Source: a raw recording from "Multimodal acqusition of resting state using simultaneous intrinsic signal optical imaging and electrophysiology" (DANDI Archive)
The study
Sensorimotor cortex of two anesthetized squirrel monkeys was imaged over 35 sessions while a 32-channel linear electrode array recorded neural activity. The collection was made so that spontaneous blood-related fluctuations could be compared with local neural activity.

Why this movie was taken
It is one recording of many, not chosen for what it shows. Adult male monkey W (6 years), recording site somatosensory, array inserted, no stimulus. No dye or genetic label is used: 630 nm light reflected from the cortical surface is followed. Left: still reference photo of surface vessels, contrast-stretched and repeated in every frame. Right: reflectance change (dR/R), fixed contrast from -0.094% (black) to +0.094% (white); mid-gray is none, darker usually means more deoxygenated hemoglobin, brighter less. This is a slow, indirect sign of neural activity and does not resolve single cells. Harsh black-and-white speckle is likely glare, the electrode or noise. The clip runs 0 to 159 s, 160 frames, about 1 s each (2 raw frames averaged, from raw frames 761-1080 of 1810, at 2 Hz). The authors' data were already processed, apparently filtered to slow fluctuations; 0.7 px smoothing was added. No motion correction was added. Scale unknown; view may be rotated or mirrored. The electrode signal is not shown.

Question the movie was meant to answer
Does reflectance change across the cortical surface at rest, and if so where, when and in which direction?

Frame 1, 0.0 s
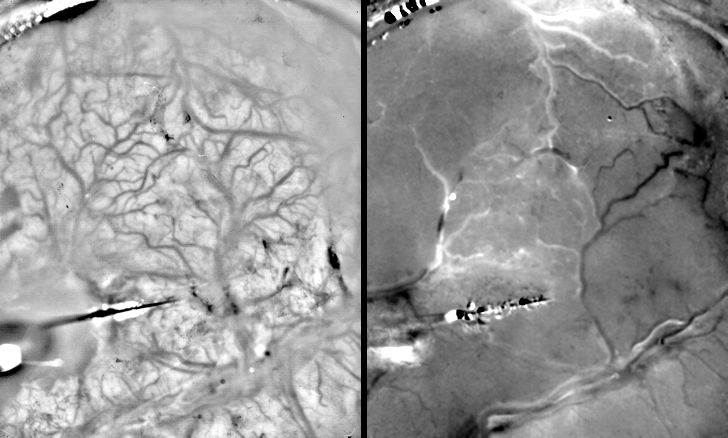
The system is the sensorimotor cortex of an anesthetized squirrel monkey with the blood supply that feeds it. Pial arteries on the surface send branches down to capillaries among neurons and astrocytes, and veins bring the blood back up. In other work, local activity raises oxygen use, while signals from neurons and astrocytes relax arterial muscle; the extra inflow usually outweighs that use and washes out deoxygenated hemoglobin seconds later. Because this pigment absorbs 630 nm light strongly, veins and tissue report the balance without dye. With no stimulus, the recording asks whether that balance drifts on its own; vasomotion, breathing and blood pressure could move it too.

The resting cortex is already uneven. A branching vessel, probably a vein, carries darker, more deoxygenated blood from one side of the window, while vessels and tissue nearer the electrode are brighter, so neighbouring drainage territories seem to be in different states. Where these branches join, and along the large vessel beyond the electrode, light and dark strands run side by side. They may be unmixed venous streams from different territories, although slight vessel movement can also produce paired edges. One frame cannot show direction of change or link it to neural activity.

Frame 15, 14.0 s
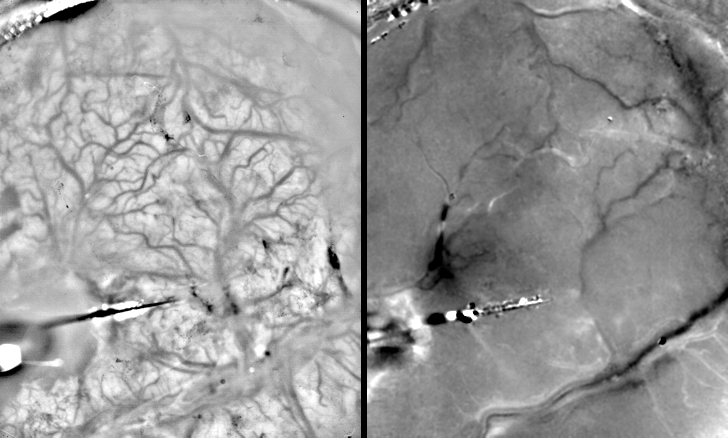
The resting cortex is swinging between better and poorer oxygenation, and its territories are out of step. The side branch that carried deoxygenated blood brightened by 5-7 s, then darkened again by 12-14 s. A cycle of about 14 s is somewhat slower than the local oscillations near 0.1 Hz described in human cortex (PMC6099526), and slow filtering hides anything faster, so vasomotion is only one possibility.

Beside the electrode, the small vessels and tissue stayed bright until about 7 s, faded by 9 s, and then darkened around a converging vein between 9 and 12 s, deepening by 14 s. Across the large vessel, the cortex went the opposite way, its fine vessels turning from dark to bright. Opposing changes show local differences but cannot exclude a shared cause such as blood pressure: the window's average stays near zero, so a shared change was probably subtracted, which can itself create opposing signals (PMC4923135).

At the far edge, tissue darkened at 7-9 s while its vein was still bright; the vein darkened afterward. Deoxygenated blood probably formed in capillaries and then drained into it. Arteriolar constriction or higher oxygen use could start this; without the electrode signal, neither can be singled out.

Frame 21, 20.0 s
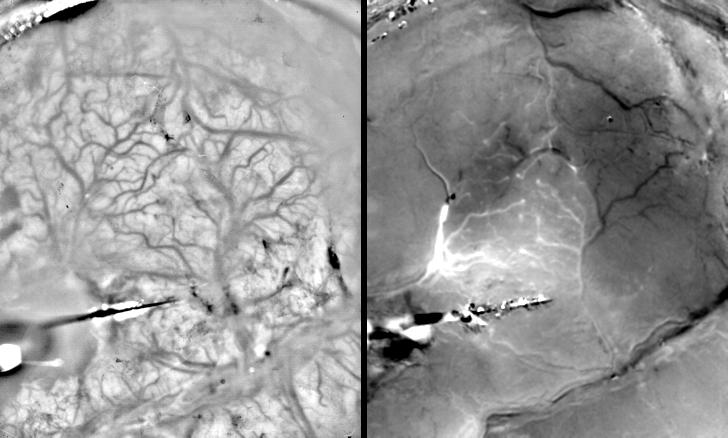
The cortex beside the electrode has swung from oxygen-poor to oxygen-rich, most likely because its arterioles relaxed and fresh blood flushed deoxygenated hemoglobin downstream. The order fits: the converging vein was still dark at 15 s, tissue and fine side branches brightened at 16-17 s, and the vein itself turned bright from 18 s. By 20 s, bright points cap several branches, probably where venules rise to the surface. Falling oxygen use could also contribute.

The patch apparently drains two ways, since its opposite branches feed a second vein. There, the patch side turned bright while the branch from the neighbouring territory stayed dark, and the two run side by side past their junction, which strengthens the unmixed-stream reading.

That neighbouring tissue darkened from 18 to 20 s, and the bright fine vessels across the large vessel faded, so territories remain out of step. The patch tissue was last this oxygen-rich at 1-2 s, so its swing takes nearly 20 s, roughly 0.05 Hz and clearly slower than vasomotion near 0.1 Hz.

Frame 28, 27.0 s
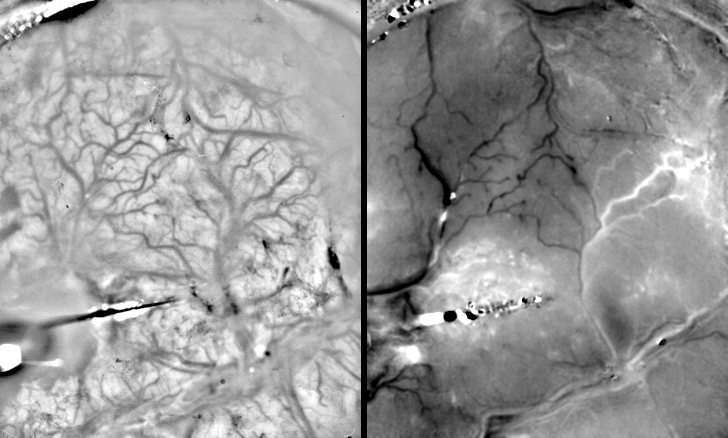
The two neighbouring territories have traded states: fresh blood is now flushing the one that was oxygen-poor, while the electrode-side patch loses its oxygen surplus from its outer part inward. Its outlying branches darkened by 24 s, and the vein feeding into the converging vein followed by 26-27 s, leaving mainly tissue near the electrode bright.

In the neighbour, far-edge tissue was bright by 24 s and its draining vein turned from dark to bright between 22 and 24 s, with wider tissue following by 27 s. Arterioles there probably dilated first near the far edge. A focal dark area beside that vein peaked at 22-24 s and cleared by 27 s; oxygen use ahead of inflow or a brief flow drop could explain it.

At the shared vein, the bright and dark sides swapped along with their branches, favouring unmixed streams. Tissue nearest the electrode has stayed bright for about 11 s, so its rhythm looks slower and less regular than the neighbour's first cycle of about 14 s.

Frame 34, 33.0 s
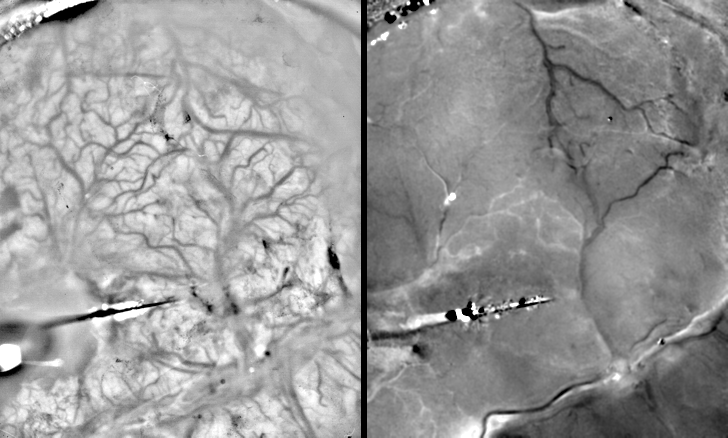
The territories are trading states again: the electrode patch is being flushed with oxygenated blood from its outskirts, while the neighbour's draining vein fills with deoxygenated blood. Outer patch tissue lightened from about 29 s, its dark branches faded, and by 32-33 s fine branches and the upstream part of the converging vein were bright. Tissue beside the electrode moved the other way, fading from 30 s and turning darker than its surroundings by 33 s, so the patch contains at least two out-of-step zones.

In the neighbour, darkening began at the far-edge branches by 29 s and advanced to the junction by 32-33 s, as expected for downstream drainage. Surrounding tissue was still bright at 29-30 s, unlike the earlier tissue-then-vein order. The blood probably came from outside the visible area, though a widening vessel, even an artery, would also darken. Beyond the large vessel, cortex darkened by 33 s; that vessel's paired strands sharpened, so movement remains possible.

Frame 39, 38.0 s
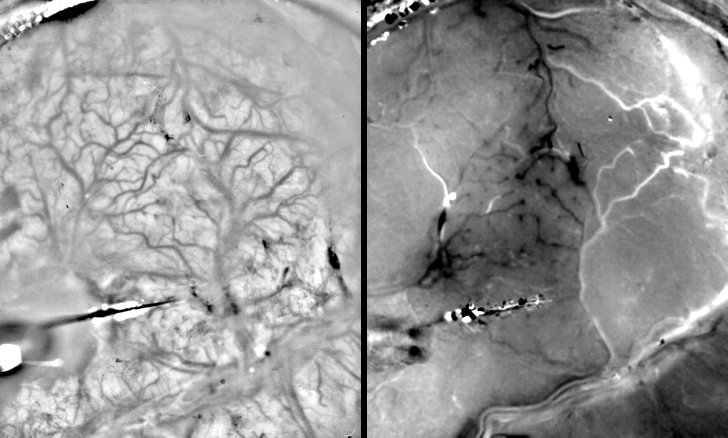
The territories have traded states again, this time more strongly: oxygenated blood is flushing the neighbour's veins while deoxygenated hemoglobin builds up through the electrode patch. Far-edge tissue in the neighbour brightened at 34-35 s, and its feeder branches turned from dark to bright at 35-36 s and strengthened to 38 s. Tissue before vein again suggests arteriolar dilation with venous washout. This makes the artery alternative in my last note less likely, though vessel narrowing could also brighten them.

The patch's outer flush was brief. Its fine branches lost their brightness by 35 s, dark points appeared at 36 s, probably venules surfacing, and the branches and converging vein darkened by 37-38 s. The darkening spread from tissue already dark beside the electrode, but also began separately around the central vein, where a focal dark spot appeared at 34 s. Reduced inflow or higher oxygen use could explain both.

Electrode-side darkening has recurred after about 22 s, while the neighbour's veins brightened again after about 14 s, so one shared rhythm seems unlikely.

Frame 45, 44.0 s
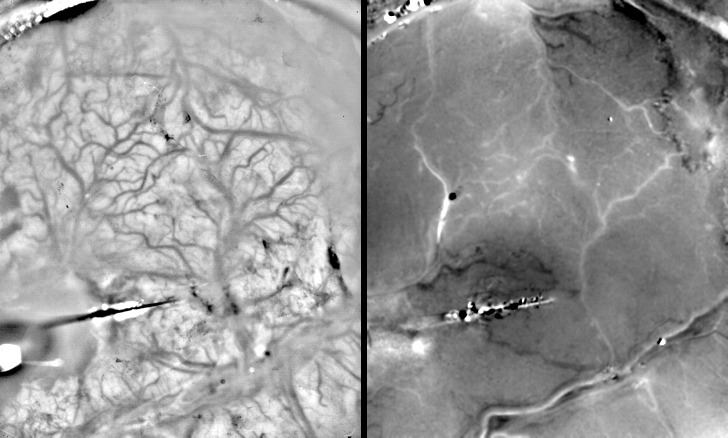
The outer patch is recovering from its oxygen-poor phase as fresh blood probably washes out deoxygenated hemoglobin, while the neighbour's oxygen surplus wanes. Patch branches and the central vein stay dark to 39 s, fade through 41 s and turn bright by 43-44 s. The converging vein's downstream end brightens last, as drainage would predict. Tissue beside the electrode stays dark, supporting a separate, slower zone; delayed dilation or sustained oxygen use could hold it there.

In the neighbour, far-edge tissue darkens from 41 s while its vein is still bright but fading, again tissue before vein, although the ragged texture there may include movement. Cortex beyond the large vessel swings from dark to bright.

The outer patch has brightened again after about 11 s, but that is close to the fastest rhythm the slow filtering keeps, so it is weak evidence for vasomotion near 0.1 Hz. Several territories cross neutral together near 42 s. A shared drive could be acting, but the window's average is held near zero, so this movie cannot show it.

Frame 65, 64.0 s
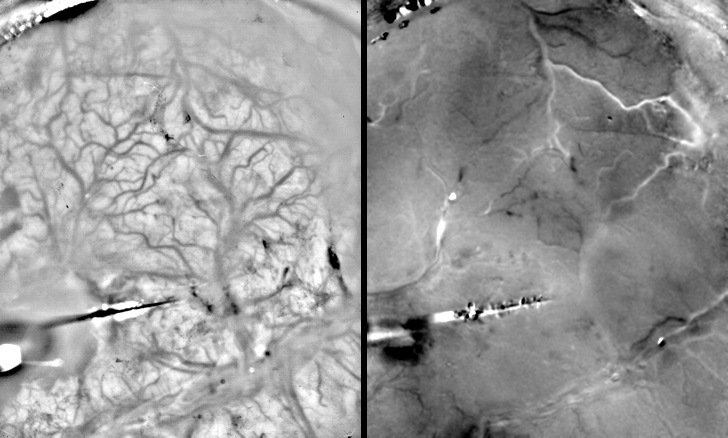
The electrode patch passes through its deepest oxygen-poor phase yet, then recovers, most likely because renewed inflow washes it out. Its converging vein starts to darken at 47 s while outer branches are still bright, so the first deoxygenated blood probably comes from the already dark electrode-side zone. The branches follow by 51 s, the whole patch is darkest near 57 s, and by 64 s electrode-side tissue and vein are bright while central branches stay dark. Strong dips near 14, 38 and 57 s suggest a rhythm slower than 0.1 Hz.

Across the shared vein, a rounded territory darkens at 47 s and is bright by 54-57 s. The vein then has a dark patch-side edge and a bright far edge, again fitting unmixed streams.

In the neighbour, tissue brightens by 54 s as its large branches darken to 57 s; by 61-64 s both reverse. Delayed drainage could explain this, but so could an artery dilating and then constricting, so I dismissed that alternative too readily at 38 s.

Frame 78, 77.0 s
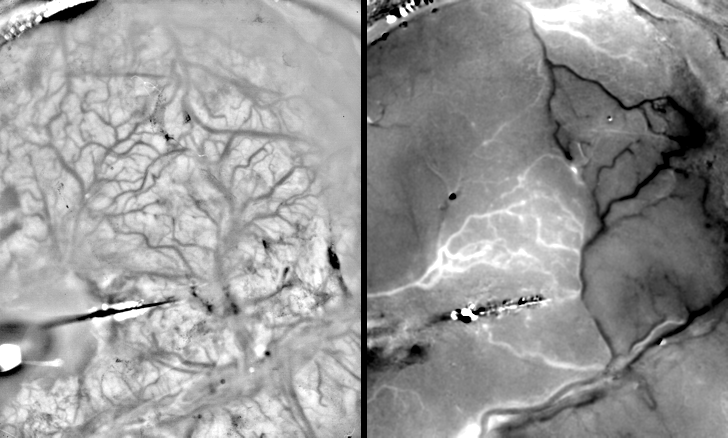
The patch flips from oxygen-poor to oxygen-rich while its neighbour does the reverse, giving the sharpest contrast so far. Fresh blood probably floods the patch: its remaining dark central branches fade by 68 s, brighten by 70 s from the outskirts, and peak near 73-75 s. By 77 s the outer branches wane while the converging vein stays bright, as late drainage would predict.

In the neighbour, the lower branch darkens at 70-73 s and the upper one by 75 s, along with tissue at the far edge. The rounded territory darkens too. Falling inflow or rising oxygen use there could explain this. The darkening then reaches the vessel upstream of the patch by 77 s.

The neighbour's dark blood continues along the far edge of the shared vein, and beyond the electrode light and dark strands run on together. This continuity favours veins carrying unmixed streams over the dilating artery I raised at 64 s, though spreading from a common far-edge trunk leaves that possible.

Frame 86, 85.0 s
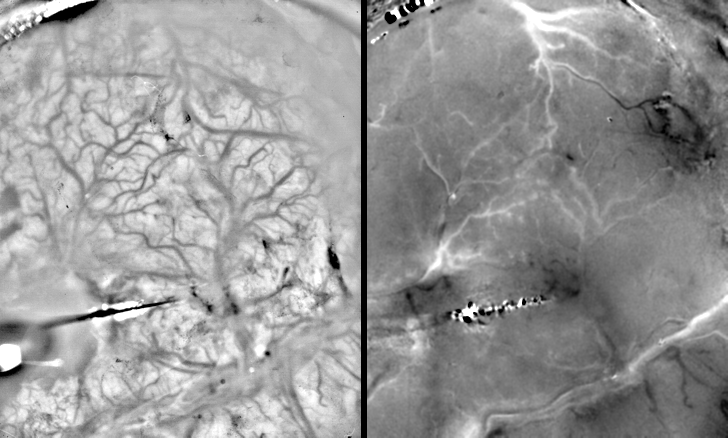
The neighbour's oxygen-poor phase ends quickly, most likely because inflow recovers and washes out deoxygenated hemoglobin. Its lower branch and the rounded territory lose most of their darkness between 78 and 82 s, and by 84-85 s that branch and the large vessel beyond the electrode have turned bright. Recovery is uneven: the upper branch thins but stays dark toward the far edge, while the trunk it joins and the vessel upstream of the patch brighten by 84-85 s.

The patch's surplus wanes from 80 s, especially downstream in the converging vein. At 84-85 s a focal dark zone with fine dark vessels appears at the electrode tip, and the adjoining lower shared vein stays dark while its upper part is bright, as expected if it drains that zone. Local oxygen use outrunning inflow, or arteriolar constriction, could produce it; the electrode signal would be needed to tell. Cortex beyond the large vessel darkens simultaneously, so the territories again move oppositely.

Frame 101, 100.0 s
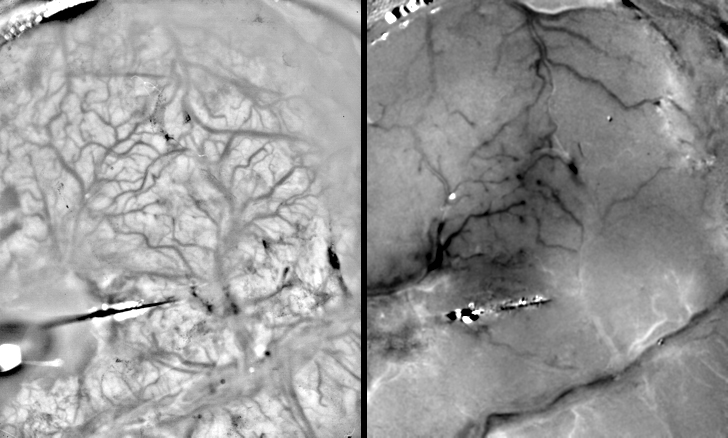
The electrode patch falls into another deep oxygen-poor phase as the rounded territory across the shared vein recovers. The focal dark zone at the electrode tip peaks near 88 s and clears by 90-92 s, leaving bright tissue beside the converging vein. By 98 s, tissue along the electrode and the patch branches darken together, and by 100 s the converging vein and central branches are strongly dark. Falling inflow or rising oxygen use could do this. The rounded territory dips at 88-92 s and is bright by 100 s, probably through renewed inflow.

The upstream trunk darkens from 92 s, and the neighbour's branches and the large vessel follow by 95 s, before the patch. Adjacent tissue does not darken to match, so blood from elsewhere or vessel widening is plausible.

The lower shared vein was already mostly bright at 88 s while the electrode tip was darkest, weakening my drainage link at 85 s. With the patch bright near 77 s and this dip about 43 s after the last, the slower rhythm proposed at 64 s looks irregular.

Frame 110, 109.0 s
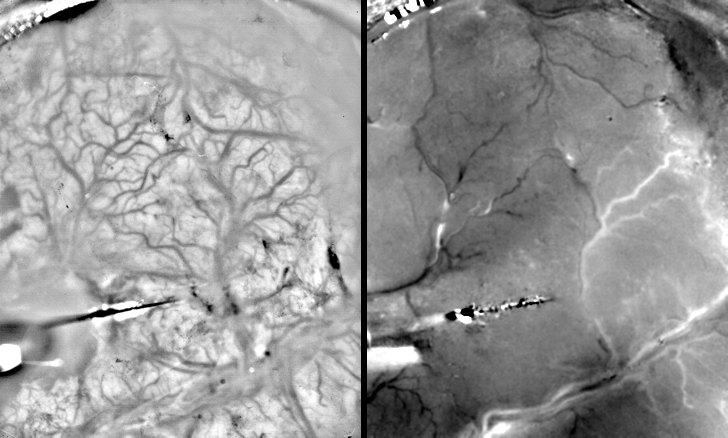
The patch reaches its darkest point at 103-104 s, then clears within about 5 s, most likely because arterioles reopen and inflow washes out deoxygenated hemoglobin. Tissue and central branches fade by 108 s, while the converging vein's downstream end clears last, fitting delayed drainage. Fine bright branches appear at 106 s, and a bright strand in that vein lengthens beside dark ones, probably an early stream of fresher blood, though slight vessel movement could contribute. The dip's true minimum comes about 46 s after the 57 s one, slightly later than I implied at 100 s.

In the neighbour, the lower branch brightens from the far edge at 102-103 s, followed by the shared vein's far edge and then the large vessel by 104-109 s. This downstream order favours venous washout. The shared vein's patch side stays dark meanwhile, again like unmixed streams.

Cortex beyond the electrode darkens from 104 s, and its fine vessels darken by 108 s; the straight-edged bright block beside it is probably electrode glare, so I would not read the tissue at its border.

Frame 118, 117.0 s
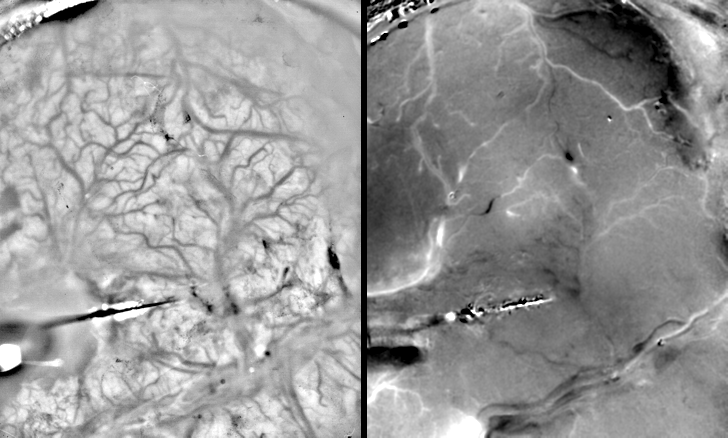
The electrode patch completes its recovery, then begins a new oxygen-poor phase nearest the electrode. Between the electrode and the converging vein, tissue brightens by 112-114 s while that vein's downstream end is only fading; the vein turns strongly bright at 116-117 s, when the outer branches are bright too. Tissue before vein again fits arteriolar inflow followed by washout. By then, tissue at the electrode tip and the adjoining lower shared vein are darkening, as is the cortex on the vein's opposite side. Inflow is probably falling there, although rising oxygen use is possible.

The neighbour's bright branches wane to thin lines. The upstream trunk's branches stay dark to 114 s, then turn bright by 116 s while far-edge tissue nearby remains dark, so incoming blood or vessel narrowing could explain it. Cortex beyond the electrode recovers.

A short vessel segment in the patch runs opposite to its neighbours, bright then dark; this favours movement or an artery, and weakens my fresh-stream reading at 109 s.

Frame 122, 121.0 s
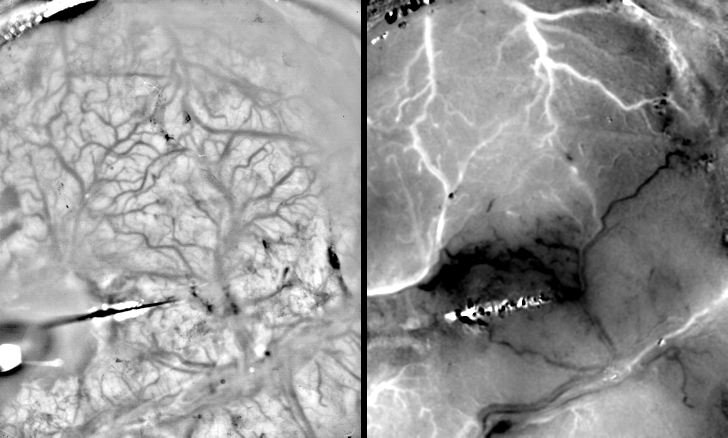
The electrode-side zone plunges into a steep oxygen-poor phase while the outer patch and upstream territory gain oxygen, so inflow is probably falling locally. Blood could be shifting between territories, but the window's average is held near zero, so opposite changes do not prove it; rising oxygen use also remains possible. Between 118 and 121 s, fine venules and tissue there become intensely dark, and the darkness edges outward. Yet the converging vein beside it brightens, so this blood probably drains mainly to the lower shared vein, which darkens with it, unless drainage to the converging vein is simply delayed.

The upstream trunk brightens first, then progressively finer branches, and surrounding tissue lightens by 121 s. That weakens the vessel-narrowing reading at 117 s, since a constricting artery should starve its tissue.

In the neighbour, the lower branch, its main draining vein, loses its brightness at 118 s and darkens from the far edge to the junction by 119 s, while the upper branch brightens with the trunk. Tissue near the lower branch darkens far less, so incoming venous blood or a widening vessel fits. Below the junction, its dark strand runs beside a lighter upstream one, again like unmixed streams. The large vessel's far strand brightens. Cortex beyond it is bright at 118 s but fades to neutral on average by 121 s, with one fine branch turning dark.

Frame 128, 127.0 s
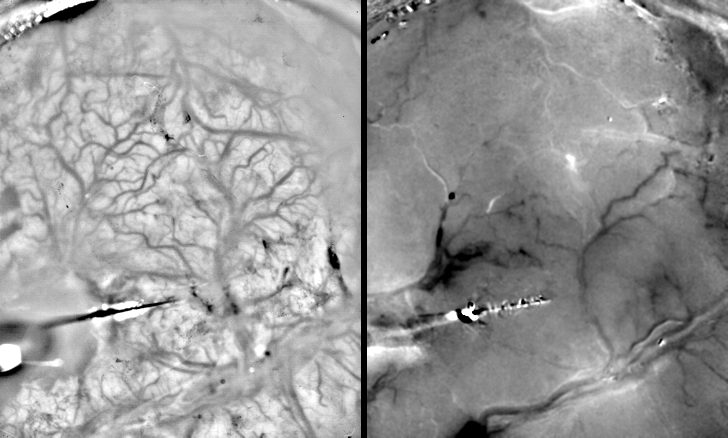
The electrode-side zone comes out of its oxygen-poor phase, most likely because inflow returns and flushes deoxygenated hemoglobin into veins. The zone stays very dark to 123 s, then clears first at the electrode tip; by 127 s most tissue is near neutral, with dark venules remaining beside the converging vein. That vein's downstream end turns from bright to dark from 124 s while its upstream part is still bright, so the zone drains there too, after a delay, and my suggestion at 121 s that it emptied mainly into the lower shared vein was too strong.

The surplus in the upstream trunk and outer patch fades together, most quickly after 124 s.

In the neighbour, the vessel skirting the rounded territory and a focal area within that territory darken by 123-125 s, following the lower branch, whose darkness then eases. Reduced inflow or higher oxygen use fits there. The large vessel's bright strand fades into darker ones.

The short patch segment again opposes its surroundings, dark then bright, as does a spot on the central vein; movement or an artery remains likelier than drainage.

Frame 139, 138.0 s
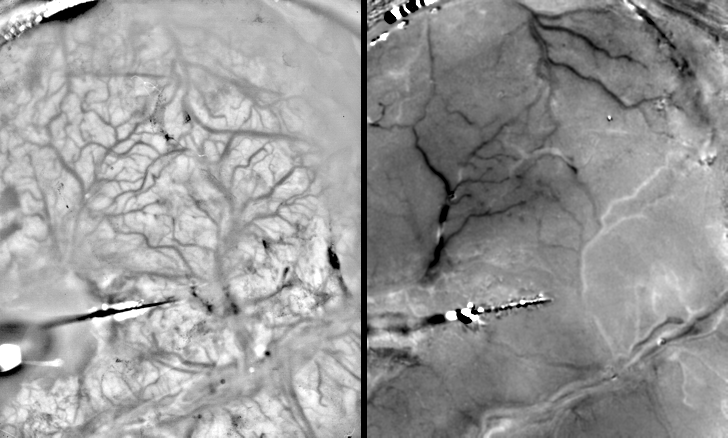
The rounded territory goes through its deepest oxygen-poor phase yet and recovers within about 8 s, most likely because inflow falls and then returns, although rising oxygen use could start the dip. Its tissue darkens broadly from 129 s and is darkest at 131-132 s. The darkness stops sharply at the shared vein while electrode-side tissue opposite is bright, suggesting a border between supply territories. By 138 s, bright venules occupy the area that was focally dark at 127 s.

The neighbour's lower branch and the vessel skirting the rounded territory recover separately. The lower branch brightens from the far edge at 134 s, after far-edge tissue there lightens but while the rounded territory is still dark; the skirting vessel brightens with that territory at 136-138 s. Veins draining different tissue would do this.

In the outer patch, the converging vein's upstream part darkens by 132 s, before most tissue does at 136-138 s, so incoming venous blood or widening is plausible. The upstream trunk and the neighbour's upper branch, which joins it, darken too. The spot on the central vein turns dark, then fades beside a newly bright arched vessel, again suggesting movement or an artery.

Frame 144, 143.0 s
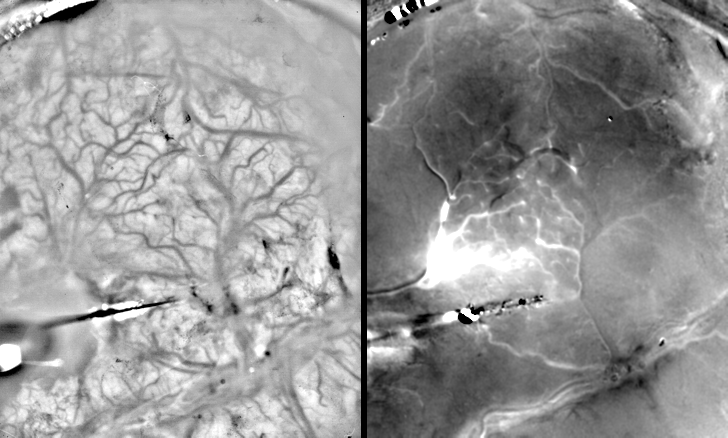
The electrode-side patch receives the strongest oxygen-rich flush so far, most likely because its arterioles dilate and inflow outruns oxygen use. Tissue there is only slightly bright until 139 s; venules light up at 140 s as the converging vein's downstream end turns from dark to bright, and by 142-143 s the signal saturates. Other bright venules join the patch side of the shared vein, confirming that the patch drains both ways.

The arched vessel, bright when the patch was oxygen-poor, is dark by 142-143 s and continues into the short patch segment that has opposed its surroundings. Together they look like an artery widening to feed the flush, though movement is not excluded.

The outer patch, already darkening since 136 s, is darkest near 141 s, before the flush nears its height, so it was not simply robbed by it; a separate fall in inflow is possible. The upstream trunk's branches turn from dark to bright by 143 s while their tissue darkens. That fits constricting arteries and revives the narrowing I discounted at 121 s, although incoming venous blood could also brighten them. The rounded territory's surplus wanes.

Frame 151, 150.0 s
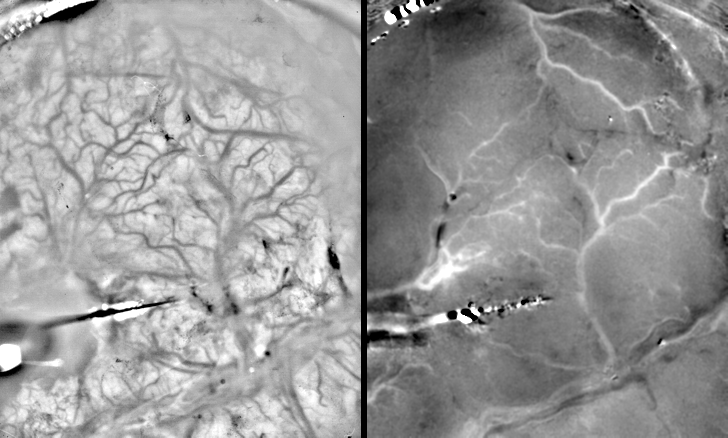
The electrode-side patch spends its oxygen surplus while the upstream and neighbouring territories gain theirs, most likely because inflow falls in the first and rises in the others. The flush peaks near 144-145 s, then fades quickly from 148 s; by 150 s tissue at the electrode tip is slightly dark, while the converging vein's downstream end is still bright, as late drainage would predict. The arched vessel's darkness fades with the flush, which strengthens its reading as a dilating artery returning to size.

In the neighbour, a straight vessel darkens at 144-145 s, before nearby tissue lightens and the lower branch turns strongly bright by 146-148 s. It may be an artery widening to supply that inflow, and by 147-149 s a dark side branch runs from it toward the arched vessel, as in one arterial tree. The surrounding tissue was already dark, however, so its own deoxygenated blood could also explain the darkening. The lower branch's brightness then runs down the shared vein. The upstream trunk strengthens as its tissue lightens, favouring washout over the constriction I revived at 143 s.

A short converging-vein segment flips from bright to dark between brighter stretches, more likely slight movement or a diameter change than passing blood.

